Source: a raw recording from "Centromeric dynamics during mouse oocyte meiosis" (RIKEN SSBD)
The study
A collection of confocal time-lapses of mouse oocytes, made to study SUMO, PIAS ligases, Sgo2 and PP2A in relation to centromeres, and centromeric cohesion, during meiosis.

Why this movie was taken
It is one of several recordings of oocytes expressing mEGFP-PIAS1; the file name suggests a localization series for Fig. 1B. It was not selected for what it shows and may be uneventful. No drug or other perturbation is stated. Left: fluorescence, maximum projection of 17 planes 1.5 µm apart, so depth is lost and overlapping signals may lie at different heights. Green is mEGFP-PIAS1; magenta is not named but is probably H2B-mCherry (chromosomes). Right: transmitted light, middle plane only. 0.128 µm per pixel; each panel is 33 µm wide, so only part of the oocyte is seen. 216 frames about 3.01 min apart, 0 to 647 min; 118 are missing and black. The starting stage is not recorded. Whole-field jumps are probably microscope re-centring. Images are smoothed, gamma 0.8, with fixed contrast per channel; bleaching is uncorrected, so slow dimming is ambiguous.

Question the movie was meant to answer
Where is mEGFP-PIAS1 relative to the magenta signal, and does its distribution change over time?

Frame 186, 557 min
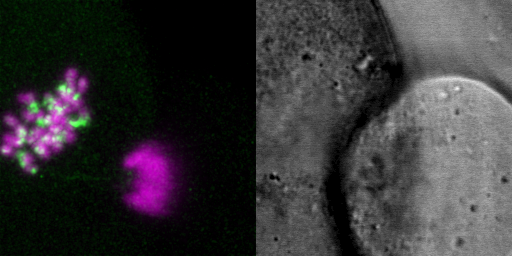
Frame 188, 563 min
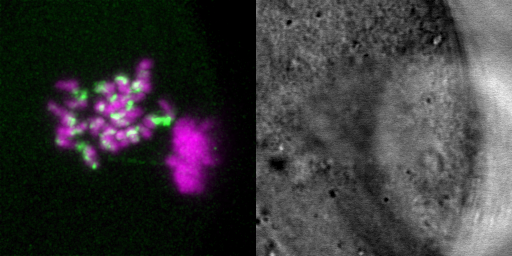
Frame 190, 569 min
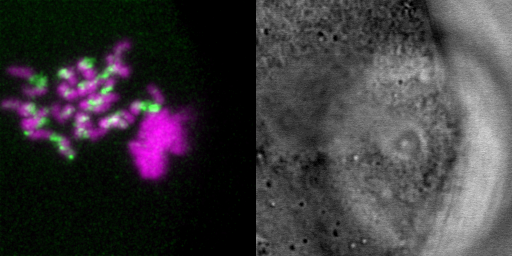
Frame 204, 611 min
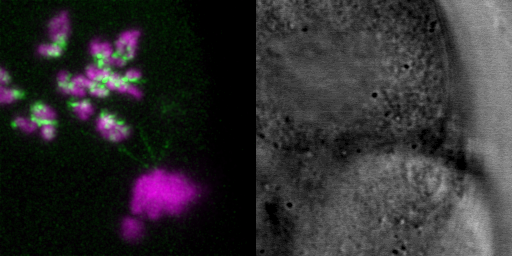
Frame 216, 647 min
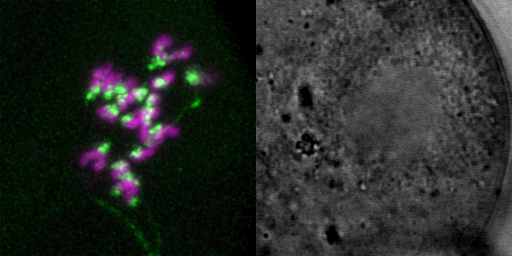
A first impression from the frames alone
Histone-free PIAS1 threads link the oocyte side to the polar body long after separation. Seen: one thin thread at 554-563 min, lost by 569, then several that fan out on the oocyte side and converge toward the polar body by 599-611 min. Some end near a dyad cluster at 611 min; others converge at the boundary, short of polar-body chromatin, at 623 min. They persist to 647 min with no detectable H2B-like signal. Inference: midbody or midzone microtubules gathered by the contractile ring would give this fan. Histone-poor DNA threads between separated sets are a less expected but testable alternative, since SUMO ligases act on DNA-linkage factors in other systems.

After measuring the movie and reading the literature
PIAS1 threads between egg chromosomes and polar body
In one mouse egg, about 100 minutes or more after its first division, thin threads carrying a fluorescent SUMO ligase but no detectable histone signal run from near the egg's chromosomes towards the junction with the polar body; what they are made of was not tested, and none of the other five movies opened shows them.

What the threads are made of cannot be tested here: there is no tubulin, DNA dye, drug or mEGFP-only control, and the stack is projected. They occur in 1 of 6 movies, and none of the other five is a clean test.

After the first meiotic division the egg keeps one chromosome set and the other goes to the polar body. In this oocyte the sets are apart by 454 min. About 100 min later thin mEGFP-PIAS1 threads run from near the retained chromosomes towards the polar-body boundary, in all 13 imaged frames to 647 min.

The threads are real features of the images. In 11 isolated stretches green is about 1.9 to 3.2 times the flanks, and none shows a red rise. Parallel control paths exceeded the thread at frame 189 and in the lower 216 path, where bright neighbours lie close, so those add no proof. The first thread is still present at 569 min. It ends in a histone-free PIAS1 patch at the boundary, visible from 533 min. The later threads form two structures: a frayed, tapering bundle and a beaded V.

The V is the unexpected part. Its apex was 3.2 µm from polar-body chromatin at 623 min and 13.6 µm at 632, and 5 µm closer to the chromosome centroid. This suggests release and recoil, but frames are missing between, no clear V is seen at 641 min, and a nearby chromosome was out of focus, so a depth change could mimic it. Apex brightening by 647 min is partly shared by all chromosomes.

The commonplace explanation is midbody microtubules: mouse oocytes keep a midbody remnant into metaphase II, and the patch also appears in L2. Against it, PIAS1 shows no midzone or spindle fibres earlier. Stretched histone-poor DNA is the rival: the V's strands lead towards chromosomes. But no thread was traced from egg to polar-body chromatin, and none spans anaphase. I favour microtubules (about 55%) over DNA (about 25%).

Replication is absent. L2 ends about when threads begin; L12 runs later without threads, though with high background; L3 loses the site; PIAS3 and PIAS4 oocytes do not reach the stage.

The likely source, Ding et al. 2018, is known only by citation and was not read. The nearest opened papers are the mouse meiotic midbody and worm GEI-17/PIAS between anaphase chromosomes. What remains new, in passages I could read, is late PIAS1-positive threads in a mouse oocyte, seen once.

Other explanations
1. H2B-poor DNA or stretched pericentromeric chromatin coated by PIAS1, about 25%. For: beaded strands, V arms pointing towards chromosomes, apex moving from 3.2 to 13.6 µm from polar-body chromatin in 9 min, strand joining a PIAS1 patch at 647 min. Against: 0 threads traced from egg chromosome to polar-body chromatin; none spans the anaphase gap; no H2B; V seen in one oocyte and identity across frames inferred.
2. Mixed nature (bundle microtubules, V a chromosome-to-chromosome link): not separable; shared among the above.
3. Overexpression polymer, SUMO/PIAS1 aggregate, actin or intermediate filament, about 15%. For: expressed fusion, one oocyte. Against: directed geometry towards the boundary.
4. Artefact, membrane fold, bleed-through or autofluorescence, about 5%. Against: 13 of 13 imaged frames, no red counterpart, no matching fold in transmitted light. An mEGFP-only control is missing.
PROJECTION: it cannot create the threads themselves, but it can make strands at different heights appear to converge, touch chromosomes or cross the boundary. The right-hand chromosome is blurred at 611-623 min and sharp at 647, so it was near or beyond the stack edge; a shift of the stack could shorten or brighten the V without recoil. Missing frames prevent continuous tracking. Transmitted light is one plane only.

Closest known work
NEAREST OPENED: PMC10654508 (opened in part): mouse oocyte midbody with PRC1, MKLP1/2 and a remnant kept to metaphase II. Same place and time; PIAS1 not in the passages read. Left as new, if real: PIAS1 on threads and a patch at this site.
PMC6679583 (opened in part): SUMO and the PIAS orthologue GEI-17 between separating worm oocyte chromosomes in early anaphase I; diffuse and brief, not late threads. So PIAS family protein in the midzone is not new in itself.
PMC8699862 (opened in part): satellite-DNA associations of non-homologous chromosomes in mouse spermatocytes; cites metaphase chromatin bridges (Kuznetsova 2007, not opened). Resembles the V; no PIAS1.
PMC3338505, PMC8565832, PMC6226235 (abstracts only): ultrafine DNA bridges with PICH/BLM; different protein and stage.
PMC4616058 (abstract only): SENP3 on mouse oocyte spindles.
PMC12436617 (opened in part): cites source paper; no threads in passages read.

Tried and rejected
Looked for threads in the anaphase midzone and the hour after division: none, though by then the field sat on the polar body. Looked for the threads in red at gain 6: none seen. Looked for replicates in five movies: 0 of 5 with threads, none a clean test. Rejected 'lost by 569 min' and a single fan. A box intended for green inside the later spindle fell on chromosomes (82.5 ± 56.0) and was discarded, so absence of spindle fibres rests on viewing. Ridge controls failed at 189 and lower 216. Searches on PIAS1 in oocytes, ultrafine bridges in mouse oocytes and SUMO at midbodies gave no match. Tests that cannot be run: tubulin, DNA dye, PICH, nocodazole, GFP-only, unprojected stack.

